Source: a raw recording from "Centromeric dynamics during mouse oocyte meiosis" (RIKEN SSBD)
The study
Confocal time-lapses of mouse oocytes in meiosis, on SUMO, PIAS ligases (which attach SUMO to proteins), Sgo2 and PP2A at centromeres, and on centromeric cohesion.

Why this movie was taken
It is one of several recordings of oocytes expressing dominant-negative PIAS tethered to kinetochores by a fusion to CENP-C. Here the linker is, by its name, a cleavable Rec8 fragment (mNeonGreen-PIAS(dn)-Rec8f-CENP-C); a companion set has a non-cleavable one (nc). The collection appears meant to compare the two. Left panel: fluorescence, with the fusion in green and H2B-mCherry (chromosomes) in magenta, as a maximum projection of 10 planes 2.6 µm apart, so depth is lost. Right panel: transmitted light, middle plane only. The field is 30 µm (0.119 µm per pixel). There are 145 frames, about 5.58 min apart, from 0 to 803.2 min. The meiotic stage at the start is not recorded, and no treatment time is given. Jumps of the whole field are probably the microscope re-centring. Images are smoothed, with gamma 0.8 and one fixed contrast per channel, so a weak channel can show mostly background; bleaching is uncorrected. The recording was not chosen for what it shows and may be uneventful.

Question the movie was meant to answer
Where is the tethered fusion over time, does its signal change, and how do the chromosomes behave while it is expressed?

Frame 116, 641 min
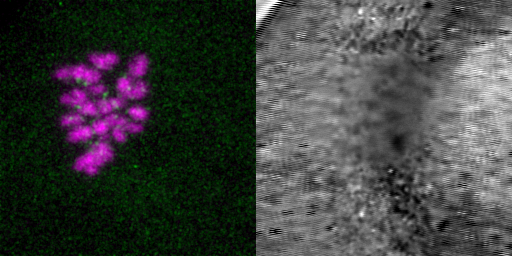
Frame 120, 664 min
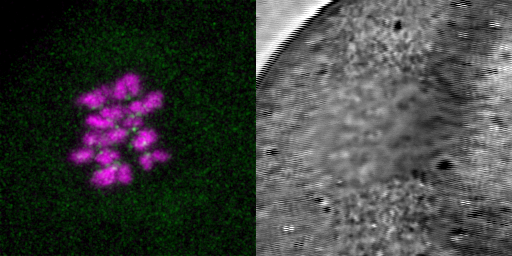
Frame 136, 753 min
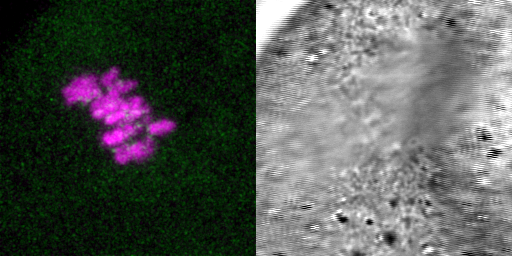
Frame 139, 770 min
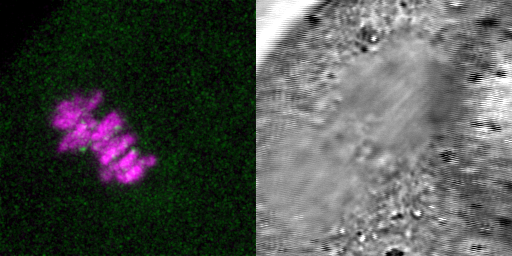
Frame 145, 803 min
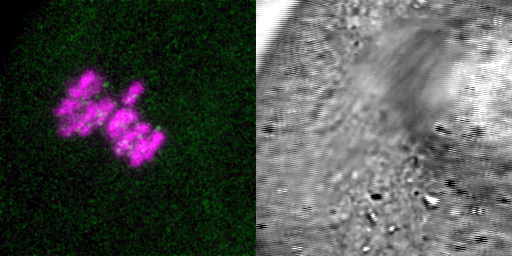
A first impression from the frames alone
Meiosis II alignment appears milder with the cleavable linker than with the non-cleavable one. Seen here: the group stays together and ends as a row with one body just off it. The notes record bodies well off the main group in 29 of 39, 16 of 49 and 43 of 44 meiosis II frames of three non-cleavable oocytes, and in none here or in one cleavable replicate; I did not recheck those movies. Inference: lasting kinetochore tethering of PIAS(dn) may impair centromeric cohesion or attachment in meiosis II, while the cleavable linker partly relieves it. Yet foci remain here and fade similarly in both, so relief may need only partial release, or the difference may be expression level or chance.

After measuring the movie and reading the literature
Cleavable linker usually, not always, spares meiosis II
In 2 of 3 mouse oocytes with the cleavable linker the chromosomes stayed together in the second meiotic division, while the third scattered small pieces like all 3 oocytes with the non-cleavable linker, so this is only a trend within a comparison the authors evidently planned.

The decisive tests, chromosome spreads, a tether without PIAS and matched expression, cannot be run on these movies, and the one test of visible release was negative. The claim must therefore be narrow: the chromosome group stays intact in meiosis II in 2 of 3 cleavable-linker oocytes and 0 of 3 non-cleavable ones.

In the main oocyte no body lies 1 um or more from the group in 43 frames, and it ends as a row with one body just off it. L44 spreads as a ring of about 20 bodies and then aligns. In the window 260-375 min after anaphase I, detached bodies occur in 0/21 and 0/19 frames of these two, and in 19/21, 12/19 and 17/19 frames of the non-cleavable oocytes. The reader was right about the movies compared. But the third cleavable oocyte, L57, scatters in 15/18, and in 38/52 with the polar-body side excluded. Fisher's one-sided p is 0.2 (my calculation).

What are the bodies? A dyad should carry 5% of the group's H2B and a chromatid 2.5%. With a wide aperture the medians are 5.9% in L23 and L44, but 2.5, 2.2 and 2.6% in L57, L3 and L14, with L13 between at 3.9%. In L14, isolated bodies at anaphase I had dyad-like signal and 4.42 um2 area, against 2.39 um2 later. This suggests that sister chromatids separated early. Several measurements weaken it: detached bodies are dim, which depth may explain; keeping only bright ones raises the shares to 2.9-4.4%; L44 falls to 3.8% per frame at a low threshold; and body counts show an excess in L57 but not in the non-cleavable oocytes. L13 may hold intact misaligned dyads.

Projection can hide or dim bodies but cannot place them several micrometres away. Polar-body chromatin enters L57's field but does not account for bodies on the other side.

The cause is untested. Green foci fade before anaphase in all six oocytes, and the remaining fractions overlap (0.25-0.46 cleavable, 0.18-0.52 not). L57 and L13 also divided late with misplaced bivalents.

The file names place both linkers in one figure. The probable source, Ding et al. 2018, could not be opened; PMC12436617, which I opened, says it showed PIAS to be required for pericentromeric cohesin after anaphase I. I give 75% that cohesion loss contributes in L57, L3 and L14, and 60% that the linker explains the group difference. This is most likely the published comparison, with one contrary oocyte.

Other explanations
(1) Chance between oocytes: 1/3 against 3/3 scattering, p = 0.2; L57 supports it. About 25%. 
(2) Expression level: not testable, because contrast is set per movie. Late cytoplasmic green is higher in nc than in L44 and L57, but L23 resembles L14. About 15% as main cause. 
(3) Poor meiosis I carried over: anaphase I at 435, 416, 521 min (L23, L44, L57) and 413, 492, 416 (L3, L13, L14); L57 and L13 were late with misplaced bivalents shortly before anaphase. It could explain these two; L3 and L14 were on time and still scattered. 
(4) Intact dyads that fail to attach, dimmed by depth: detached bodies are dim and bright-only shares rise to 0.029-0.044. Likely for some bodies in L13, where about two detached bodies are often seen; about 20% as the main account overall. 
(5) Polar-body chromatin: scatter remains after exclusion and lies on both sides of the group in L57. About 5%. 
(6) Projection: a maximum projection of planes 2.6 um apart can hide bodies in front of or behind the group (lowering counts, also in L23 and L44) and undercount group and dim-body signal; it cannot create bodies several um away.

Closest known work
Nearest opened: PMC12436617 (opened, passages). It states that the SUMO pathway and PIAS are required for pericentromeric cohesin after anaphase I (citing Ding 2018) and itself reports single chromatids when separase remains active into MII. Same outcome and stage; different perturbation. Left as new: at most the single failing cleavable oocyte and the absence of a visible linker-dependent loss of foci. 
Ding et al. 2018 (no PMC id found, NOT opened): probably the same movies and comparison. 
PMC8629431 (opened, passages): separase cleavage of centromeric REC8 in meiosis I; same timing, no PIAS tether. 
PMC8013787 (opened, passages): Rec8 deprotection at MII; background. 
PMC11496499 (opened, passages): Aurora-B SUMO-site mutants misalign chromosomes; attachment rather than cohesion. 
PMC8094117 (not opened; abstract): yeast SUMO ligases, Sgo1 and biorientation in mitosis. 
PMC5222697 (not opened; abstract): PIAS/GEI-17 in worm oocyte congression.

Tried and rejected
First body count crashed, rerun. Body counts do not show an excess in nc oocytes, probably because bodies overlap, so they are not used as support there. Foci after anaphase in L14 and L44 discarded, as the chromosomes left the field. First body-share estimate used the largest fragment as reference and inflated L44; replaced. Anaphase I calibration was uneven: L14 gave 0.029, L44 0.019 (area 2.89 um2, smaller than expected), and L3 and one L13 frame touched the edge. A linker-dependent loss of foci was looked for and not found. Searches for an open copy of the source failed; PMC9656630 and PMC7617652 had no mention.

